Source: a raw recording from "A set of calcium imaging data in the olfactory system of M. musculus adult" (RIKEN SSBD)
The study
In vivo two-photon GCaMP imaging of sensory neurons, their axon terminals in glomeruli, and mitral/tufted cells. The collection compares activity during nasal airflow and during odors at several dilutions.

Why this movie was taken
It is one trial of a concentration series that includes benzaldehyde- and valeraldehyde-containing mixtures and blanks. A living, tracheotomized adult mouse expresses GCaMP3 (brighter when calcium rises) in mitral/tufted cells; that the strip shows their dendrites in glomeruli is inferred. The odor is a mixture containing benzaldehyde, 1:2700 (inferred from the file label; proportions unknown). Artificial sniffing runs at one cycle per 0.6 s (inferred). No stimulus or breathing trace exists; odor onset near 55 s is inferred from signal timing in sampled trials, and the offset is unknown. Both panels show the same 509 x 24 µm strip, 0.66 µm per pixel, enlarged 3x. Top: fluorescence, gray. Bottom: dF/F against the mean of 48-53 s: black no change, red +30%, yellow +80%, white +150% or more, blue -25%, cyan -50%. Each of 207 frames averages 3 scans, 0.106 s apart, from 48.0 to 69.8 s of a 73 s recording. The display is smoothed, without motion or bleaching correction; the narrow strip limits anatomy.

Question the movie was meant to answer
Does fluorescence along this strip change around the time of odor delivery at this dilution, and if so where, when and in which direction?

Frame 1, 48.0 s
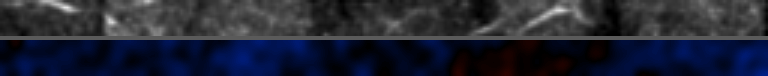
Mitral and tufted cells, the output neurons of the olfactory bulb, each send an apical dendrite into a glomerulus, where it branches into a tuft and receives glutamate from axons of sensory neurons sharing one odorant receptor. Periglomerular and short-axon cells shape that input, so an odor can excite some glomeruli and suppress others. GCaMP3 in the mitral/tufted cells brightens as calcium enters through synaptic receptors and voltage-gated channels, so it follows their activity with a lag. The mottled, grainy areas in this strip are probably dendritic tufts seen in cross-section, separated by dim gaps, and the few bright, thin processes are probably dendrites running in the plane.

The experiment will ask which of these territories respond to a dilute benzaldehyde-containing mixture drawn over the epithelium by artificial sniffing. Odor is not expected until about 55 s, so the cells are now in their resting, airflow-driven state. Calcium is slightly below the baseline mean along most of the strip and slightly above it around the bright bent process. These weak differences could reflect spontaneous firing, sniff-locked input (in other work, airflow alone can drive bulb neurons), or small tissue movement and noise; one frame cannot separate them.

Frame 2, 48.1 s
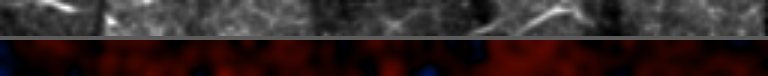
The mitral/tufted cells are still in their pre-odor state, and the signal along nearly the whole strip moves together, from slightly below the baseline mean to slightly above it within about 0.1 s. The rise crosses separate putative tufts and the dim gaps between them, with only small patches staying at or below baseline, so it does not look like one glomerulus being recruited by its own receptor input.

A shared cause is more likely. In other work, sensory neurons and bulb output cells lock to the sniff even without odor (PMC7378796), so airflow could drive many glomeruli together at one phase of the artificial sniff. GCaMP3 can follow such a step: purified protein at 37 °C binds calcium within roughly 50 ms (PMC4630588). The tissue does not shift sideways; a change in depth or brightness cannot be excluded from one step, and sniff-locked calcium should recur about every 0.6 s. The region around the bent process remains among the strongest, but its earlier distinction has largely disappeared, so it was not a stable regional difference.

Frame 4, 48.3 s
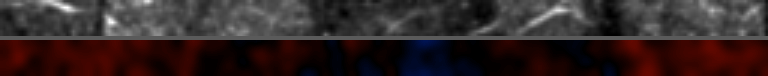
The mitral/tufted cells are still in their airflow-driven, pre-odor state, but the strip no longer moves as one. Signal first rises a little further across most of it, most clearly in the putative tufts at the two ends. About 0.1 s later the middle drops back, so the dim territory with the thin branched process falls slightly below its baseline mean, and tissue around the bent process returns close to baseline while both ends stay modestly raised.

A single brightness fluctuation shared by the whole strip therefore cannot explain everything. Glomeruli probably differ slightly in the timing or strength of their airflow input. The fall in the middle, about 4-5% of baseline in 0.1 s, is not too fast for calcium: purified GCaMP3 releases calcium with a half-time near 0.13 s at 37 °C (PMC4630588). Noise still weighs more where baseline fluorescence is low. The interval covers only about a third of the inferred sniff cycle, too little to test for rhythm.

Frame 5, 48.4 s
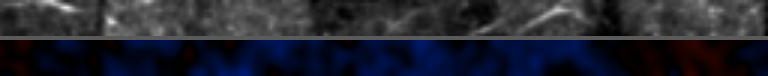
The mitral/tufted cells still show no sustained change in calcium. The decline that began in the middle of the strip now includes most of the putative tufts and the tissue around the bent process, all slightly below their baseline mean. Only the tuft nearest the right end stays modestly raised, with a trace at the far left, so both ends again fall later than the middle, the right-hand one last.

Signal has thus risen and fallen across most of the strip in about 0.4 s. One artificial sniff could drive such a swing: sensory axons release a volley of glutamate, then pumps and exchangers clear calcium before the next inhalation, quickly enough for GCaMP3 to report. The staggered fall fits glomeruli that differ slightly in input timing or calcium clearance; one frame cannot separate these. Swings of this size, roughly 10-15% from low to high, set the background an odor response must exceed.

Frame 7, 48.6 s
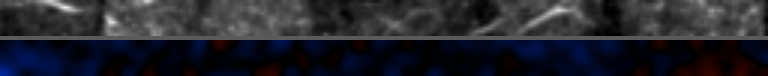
The mitral/tufted cells remain at rest, with no lasting calcium change in any putative glomerulus. The decline reaches the tuft near the right end last, leaving almost the whole strip slightly below its baseline mean. About 0.1 s later most territories recover to near baseline, and patches of the right-hand tuft are just above it. The far left stays low.

The right-hand tuft's dip is the trough of the same swing that crosses its neighbors, only slightly delayed, so it gives no sign of unusually slow calcium clearance. The strip has now gone from low to high, back to low, and begun to rise in roughly 0.6 s, close to one inferred artificial sniff. That is what airflow driving many glomeruli together would produce, since calcium can enter and clear within one such cycle. Breathing- or pulse-related depth movement could also be periodic, and one cycle cannot establish a rhythm.

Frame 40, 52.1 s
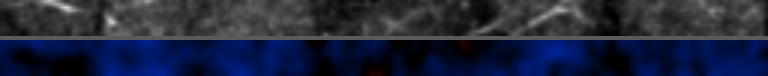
The mitral/tufted cells remain in their airflow-driven resting state: over about 3.5 s no putative glomerulus has gained or lost calcium lastingly, but all of them swing together about once per 0.6 s. The below-baseline signal across most of the strip now is the low phase of that swing, not suppression. Each cycle rises for about 0.2 s and falls for about 0.3 s, spanning roughly 10-15% of baseline.

Six regular cycles establish the sniff-paced rhythm. No matching sideways displacement accompanies it, and in stronger-odor trials of this series the swing nearly disappears from a silenced tuft while its neighbors keep theirs. Calcium driven by airflow therefore explains it better than tissue movement. Sensory neurons respond to airflow partly through mechanosensation in other work (PMC7378796).

Territories keep a slight order: the dim branched-process territory tends to turn first, and both ends lag by a few hundredths of a second. Strength is less constant. The bent-process region swings strongly near 50.0-50.7 s but barely rises in the latest cycles.

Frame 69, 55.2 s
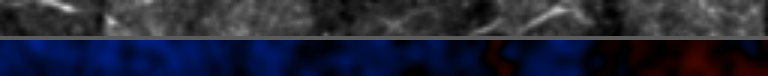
The mitral/tufted cells are still following the sniff-paced rhythm, and no glomerulus yet shows a sustained odor response. In the latest cycle, signal rises within about 0.2 s, most strongly in the tufts at the two ends. The middle and the bent-process region fall back first, the ends follow, and by 55.1 s nearly the whole strip is below baseline.

The stronger rise stops rather sharply at borders between putative tufts. Uniform movement or brightness flicker would not readily do this, so glomeruli probably differ in their airflow-driven input. The ends also stayed high longest at 48.3 s, so this is a recurring difference between territories.

The right-hand tuft alone is slightly raised again at 55.2 s, about 0.1 s before its next airflow-driven rise would be expected. It made a small early rebound near 48.6 s too, but then most of the strip was recovering with it. Because it now moves alone, this could be the first odor-driven input, given the inferred onset near 55 s. A response would have to outlast or exceed the resting swings.

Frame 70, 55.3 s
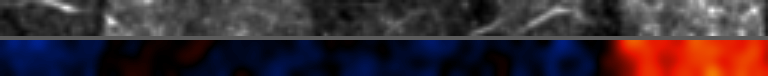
The mitral/tufted cells of the right-hand glomerulus have switched on abruptly, the first clear candidate for an odor response. Within about 0.1 s their tuft goes from barely raised to roughly 30-50% above its baseline mean, well beyond the earlier swings. The grain of the tuft brightens in place and the rise stops at the dim gap on its left, so calcium entry fits better than tissue movement.

Sensory axons sharing one receptor are probably releasing glutamate throughout this glomerulus. Synaptic depolarization and dendritic spikes would then open calcium channels across the tufts of its sister cells together, explaining why the whole territory rises at once. Which mixture component drives it cannot be told.

The slight rise at 55.2 s now looks like the foot of this response, rather than another early rebound. The other territories stay near or slightly below baseline, within their usual swings, so they show neither recruitment nor clear suppression yet.

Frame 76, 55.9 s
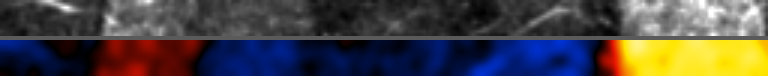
The mitral/tufted cells of the right-hand glomerulus are now building calcium in steps, which makes an odor response convincing. Their tuft climbs to about +60%, sags to about +50% near 55.6-55.7 s, then jumps to +80-90% at 55.8-55.9 s. The two jumps are about 0.5 s apart, close to the inferred sniff, so each inhalation probably delivers a fresh volley of sensory input before GCaMP3 and calcium have recovered from the last.

On the second jump, the bright-grained tuft right of the far-left gap also rises, to roughly +12-13% with sharp borders. This is only slightly above its pre-odor peaks, so it may be a weakly driven glomerulus, but one sniff-sized rise is not yet proof.

Its right-hand neighbor and the bent-process territory instead sink to about 15-17% below baseline, lower than any pre-odor trough, and largely miss this upswing, though the neighbor partly recovers by 55.9 s. The dim branched-process territory sinks about 10%. In the blank trial the bent-process territory keeps its normal swing at this time, while the neighbor dips nearly as far. Inhibition through periglomerular, short-axon or granule cells is therefore most plausible in the bent-process territory; the dip must persist to count as suppression.

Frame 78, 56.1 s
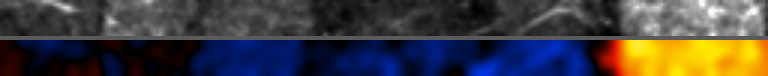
The mitral/tufted cells of the right-hand glomerulus hold their calcium near +80-90% for another 0.1 s, then ease to about +70% by 56.1 s. Glutamate input has probably waned between inhalations, letting pumps and exchangers clear calcium faster than it enters. The tuft keeps most of its gain, so the next volley would build on a raised floor.

The bright-grained tuft right of the far-left gap loses its smaller rise within 0.2 s and returns to baseline. Weak sniff-locked excitation would do this, because each small volley can be cleared before the next inhalation, but so would airflow input alone; a peak barely above its pre-odor swings cannot decide between them.

Its right-hand neighbor and the bent-process territory remain below baseline, by roughly 6-9% and 13-14%, after missing the upswing. Lateral inhibition, or reduced drive from their own sensory axons, becomes more plausible, but this is now the expected low phase; staying low through the next upswing would be stronger evidence.

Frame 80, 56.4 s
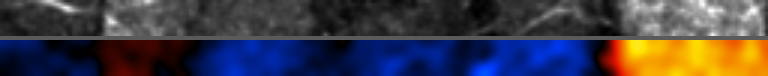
The mitral/tufted cells of the right-hand glomerulus clear some calcium between inhalations, then begin to regain it: their tuft eases to about +57% near 56.3 s and recovers to about +66% by 56.4 s. The next volley of sensory input is probably just arriving.

At 56.4 s the bright-grained tuft right of the far-left gap rises again, from slightly below baseline to roughly +5%, filling much the same territory. This comes about 0.5 s after its previous rise began, so weak, sniff-locked drive looks likely. Because it also swung before odor, this could still be airflow input rather than odor.

Its right-hand neighbor and the bent-process territory do not join this rise and sink slightly further, to about 15% below baseline. The bent-process territory has lost much of its sniff swing as well as its mean calcium: it has moved only between about -13 and -17% since 55.8 s. A focus shift would not readily remove the swing, so suppression, probably through inhibitory interneurons or reduced sensory drive, is favored over the ordinary low phase.

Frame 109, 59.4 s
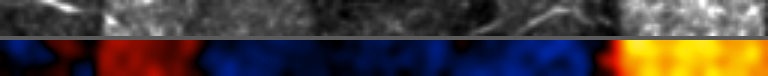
The mitral/tufted cells of the right-hand glomerulus have settled into a sustained, sniff-modulated response. About 4 s after it began, their tuft still cycles from roughly +80% near 58.9 s to +50% at 59.2 s and back to about +75% by 59.4 s. Sensory volleys probably still replace the calcium cleared between inhalations; peaks have fallen only from about +90%, so the response has adapted little.

The bright-grained tuft right of the far-left gap now peaks near +20%, about twice its pre-odor peaks, and returns only to baseline at its trough. Weak odor drive is likely, because the same tuft reaches about +60% with the 1:300 mixture.

Its right-hand neighbor has climbed from about 10% below baseline to around zero and now peaks about 0.1 s after the bright-grained tuft, at about +6% near 59.0 s, although the two rose together before odor. That looks like early inhibition giving way to delayed excitation. The bent-process territory averages about 11% below baseline, nearing it only at 59.0 s, and the dim branched-process territory about 8% below; both keep less than half their resting swing. The blank trial shows neither change, so suppression is now the better reading than bleaching or focus drift.

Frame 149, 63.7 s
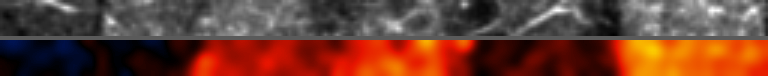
Mitral/tufted cells in the middle of the strip, at or below baseline early on, are now strongly excited after a two-stage recruitment. The neighbor of the bright-grained tuft peaks near +10% from 59.6 s and the dim branched-process territory does so by 60.8 s, while the right-hand tuft still follows every sniff. Between 61.2 and 62.0 s both climb steeply to about +35%; at 63.7 s they stand near +25% and +40%. The rise stops at existing borders, and bright grains and a faint ring-shaped profile, probably a cell or looping process, brighten in place, so focus drift explains it poorly.

The slow stage starts under continuing odor drive and cannot be purely rebound; slow changes during long odors are known in mitral cells (PMC4219419). The steep stage begins as the bright-grained tuft loses its excitation and the bent-process territory escapes its dip, peaking near +19%. That suggests release from inhibition as odor leaves, and the blank trial shows a brief bump near 61.6 s, probably valve switching.

The right-hand tuft falls from +60% to about +30% by 61.6 s, then refills to about +55% by 62.8 s with only small ripples. Residual odor or afterdischarge probably sustains it without large sniff-locked volleys.

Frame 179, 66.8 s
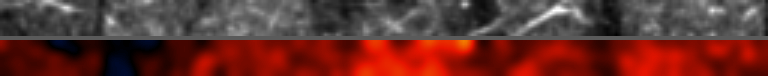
The excitation is fading, and the mitral/tufted cells are returning toward sniff-paced activity. The right-hand glomerulus has dropped from about +50% to +20-30%. GCaMP3 alone should clear faster than this 3 s decline, so residual odor, persistent sensory release or afterdischarge probably still adds calcium.

The neighbor of the far-left bright-grained tuft now swings between about +5% and +20%, and the dim branched-process territory between about +15% and +30%, down from peaks near +35% and +45%. Their late excitation is thus subsiding. The dim territory rises about 0.1 s before its neighbor, so their input timing probably differs.

The right-hand tuft is now highest when most of the strip is lowest, and dips as the others rise. Before odor it peaked nearly with them, so its sniff phase has shifted by almost half a cycle while theirs barely moved. The blank trial shows no such shift. Sniff-locked inhibition acting on residual activity, or later-firing cells dominating the same tuft, could reverse it. The bent-process territory peaks near +20%, compatible with rebound or increased airflow drive, while the bright-grained tuft has regained its resting swing around baseline.

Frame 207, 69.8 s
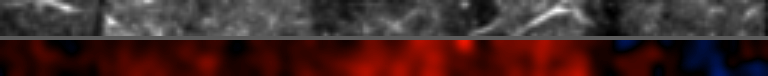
The mitral/tufted cells have largely left the odor response and returned to sniff-paced activity. The right-hand glomerulus has lost its sustained calcium, swinging from near baseline to about +15% at 69.5 s. The dim branched-process territory has also fallen, to roughly +5-15%, so some late excitation may linger there. A small bright profile beside it, inconspicuous before odor, is still about twice as bright as at rest and keeps a clear sniff swing. It is probably a cell body or process recruited with the late excitation, since it brightens late in the other odor trials too.

The right-hand tuft still peaks when its left-hand neighbors and the bent-process territory are lowest. Before odor it trailed the bright-grained tuft by only about 0.03 s; now they are nearly half a cycle apart, although the mean response is almost gone. An odor-evoked change in inhibition or in the balance of early- and late-firing cells has therefore outlasted the excitation. The dim territory again rises first, about 0.1 s ahead of the others.

Overall, the movie shows a strong response near 55.3 s, suppression in the bent-process and dim territories, later excitation in the middle, and near-complete recovery.

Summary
Mitral and tufted cells receive glutamate from receptor-specific sensory axons in glomeruli, and local interneurons shape that input. Here their GCaMP3 reports calcium in putative dendritic tufts. From 48 to 55.1 s all territories swung together by about 10-15% every 0.6 s, probably calcium driven by airflow. At 55.3 s the right-hand tuft switched on, climbing to +80-90% by 55.9 s, and repeated sniff-locked peaks until about 61.3 s show that sensory volleys probably kept renewing its calcium. The bright-grained tuft joined weakly, peaking near +20%. The bent-process and dim branched-process territories fell about 11% and 8% below baseline and lost more than half their sniff swing, and the bright-grained tuft's right-hand neighbor dipped more briefly. Middle territories then climbed slowly from about 59.6 s and steeply at 61.2-62 s. The right-hand tuft dipped to +30% at 61.6 s, refilled to about +55%, and declined from 64 s. By 69.8 s most activity was near baseline and sniff-paced, with modest elevation in the middle and the right-hand tuft's rhythm reversed.

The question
Yes. The right-hand tuft rises abruptly at 55.3 s, far above its resting swings, and stays above +25% for about 10 s. The bright-grained tuft shows weaker, sniff-locked increases. Middle territories rise later, mostly after 61.2 s. Decreases are modest but begin within 0.5 s of the response, last until about 61 s in the bent-process territory, and are not matched in the blank trial. The blank also lacks the strong right-hand response and shows only a brief bump in the middle near 61.6 s, probably valve switching, so odor probably ended near 61 s. With the 1:300 mixture the bright-grained tuft reaches about +60%, so its response grows with concentration. These are single trials without a stimulus trace, and the active component remains unknown; the late middle excitation also occurs, more weakly, with the valeraldehyde-containing mixture at 1:8100.

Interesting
1. Middle glomeruli are suppressed first and excited later. The rise starts slowly during the odor drive and steepens as that drive stops, so slow recruitment and release from inhibition may both contribute. The sequence is fairly certain, its cause is not. Recording valve and airflow traces, varying odor duration and blocking GABA receptors locally would separate these.

2. The right-hand tuft loses most of its sniff swing near 61.5 s, dips, and then regains calcium without large volleys. Lingering odorant or afterdischarge may sustain it. I am confident of the change, not of the mechanism. Imaging sensory axon terminals alongside mitral/tufted cells would show whether input or output changed.

3. The right-hand tuft reverses its sniff phase: it peaks nearly with its neighbors before odor and almost half a cycle apart from about 62.5 s to the end. The blank shows no reversal, the 1:300 trial does. Sniff-locked inhibition, or a shift between early- and late-firing cells, could cause it. Altered sniff rates and separate labeling of mitral and tufted cells would test this.

